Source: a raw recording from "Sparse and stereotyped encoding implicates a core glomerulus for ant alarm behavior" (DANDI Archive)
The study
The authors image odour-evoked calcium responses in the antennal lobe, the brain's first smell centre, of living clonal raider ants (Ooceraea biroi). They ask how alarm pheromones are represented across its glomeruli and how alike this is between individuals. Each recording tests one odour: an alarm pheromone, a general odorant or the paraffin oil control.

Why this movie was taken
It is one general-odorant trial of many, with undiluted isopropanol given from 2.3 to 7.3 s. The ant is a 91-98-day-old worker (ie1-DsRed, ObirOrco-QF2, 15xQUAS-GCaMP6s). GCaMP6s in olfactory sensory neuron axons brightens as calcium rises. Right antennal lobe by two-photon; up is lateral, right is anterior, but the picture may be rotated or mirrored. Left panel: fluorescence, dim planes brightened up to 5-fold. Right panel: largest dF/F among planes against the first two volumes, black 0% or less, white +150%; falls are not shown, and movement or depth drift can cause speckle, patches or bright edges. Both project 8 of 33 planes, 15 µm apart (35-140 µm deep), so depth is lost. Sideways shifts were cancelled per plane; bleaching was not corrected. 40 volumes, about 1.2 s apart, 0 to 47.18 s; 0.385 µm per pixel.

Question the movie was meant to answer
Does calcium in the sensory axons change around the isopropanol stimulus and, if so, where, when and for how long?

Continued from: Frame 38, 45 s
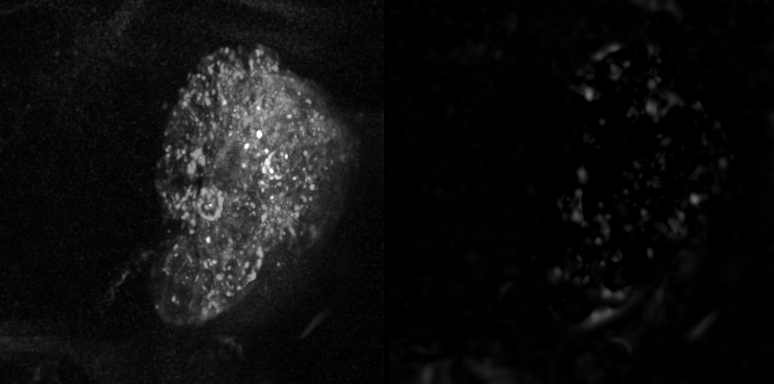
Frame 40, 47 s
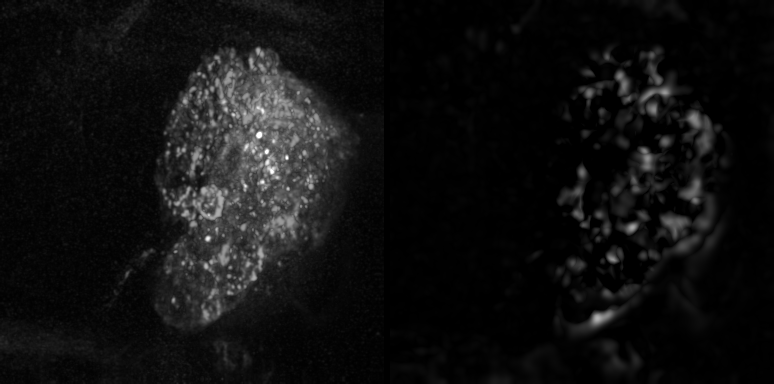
The antennal lobe ends the recording away from its near-baseline state, 40 s after isopropanol stopped, and renewed brain displacement over two volumes explains this better than many axons firing together. At 46 s a compact patch appears in the anteromedial lobe as the anterolateral ring re-forms. By 47 s that patch has broken up and dimmed, while gains spread along the anterior side and the strip at the posteromedial tip and the band outside the medial margin strengthen, much as at 39 and 44 s. Meanwhile, in raw fluorescence, the cluster near the anterior centre reduces to separate points and the one lateral to the ringed posterior glomerulus thins.

An anteromedial patch with a bright medial rim and outer band recalls 4 to 8 s, now without odour, so the patch I first favoured there is probably displaced structure. The lobe's total fluorescence again does not rise, and most of the posterolateral patches and the close anterior pair stay weak. Those remain the axons whose rise during and just after isopropanol is best explained by calcium, although movement limits how exactly they can be outlined.

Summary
Olfactory sensory axons bring odour information from the antenna into glomeruli. Spikes there admit calcium, which GCaMP6s reports before transmitter reaches the next neurons. The lobe was nearly quiet at 0 to 1 s. As isopropanol flowed, the brain shifted by 4 s, scattering gains without making the lobe brighter overall. From 5 s calcium probably rose as well: patches filled the presumably posterolateral edge, a close anterior pair and a spot nearer the centre grew steadily, and fluorescence over the posterolateral lobe climbed to about 16% above its pre-odour level by 8 to 10 s. This faded to about 6% by 13 s and 3% by 18 s. The anteromedial patch and arch flickered with the medial rim and outer band, so they are probably largely displaced tissue. At 17 s one C-shaped glomerulus jumped about 9 µm sideways and was back by 18 s. The lobe then stayed near baseline, apart from an intermittent arch, until shifts at 39, 44 and 47 s, which brought back the rim, band and central patch but neither the broad posterolateral group, the anterior pair nor the rise in fluorescence.

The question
Probably yes, with movement blurring its outline. Calcium rose in a posterolateral group of axons from about 4 to 5 s, stayed high until 8 s, was near half by 11 s and had mostly gone by 18 to 24 s. The close anterior pair rose from about 5 to 6 s, peaked at 8 to 10 s, after the odour, and fell below half by 13 s. Both therefore outlast the stimulus by several seconds, through lingering odour, slow clearance or both. The later shifts act as movement comparisons without odour and lack these features. Two other workers given isopropanol in this dataset also brightened in the lateral lobe over the same seconds, by about 6 to 8% at peak, whereas two alarm pheromone trials listed for this ant stayed near 3% or less. Smaller or mixed responses under the moving medial structures cannot be excluded, and falls in calcium cannot be seen.

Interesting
First, most of the likely responding patches lie together posterolaterally. Neighbouring glomeruli may receive axons with related receptors that share isopropanol sensitivity. In published work, 48% isopropanol often drove very broad responses in young ants but far smaller ones in two-month-olds (PMC11265976), so a restricted response fits this ant's age. My confidence in the response is moderate; repeated trials with oil controls, three-dimensional registration and a calcium-insensitive reference in the same axons would test it.

Second, the brain seems to visit recurring positions, with similar patterns returning together with structures outside the glomeruli (30 and 33 s; 39 and 44 s). Muscle contractions or haemolymph pumping could drive this, and odour might trigger the early shift. I am fairly sure of the movement, unsure of its cause; filming the body and antennae during imaging would help.

Third, the ringed posterior glomerulus changes between a filled form, a C shape and a thin ring. Its sensory axons may branch densely around the rim and sparsely in the core. I am moderately sure of the rim, less of the core; high-resolution stacks of fixed brains with a synaptic marker would show it.

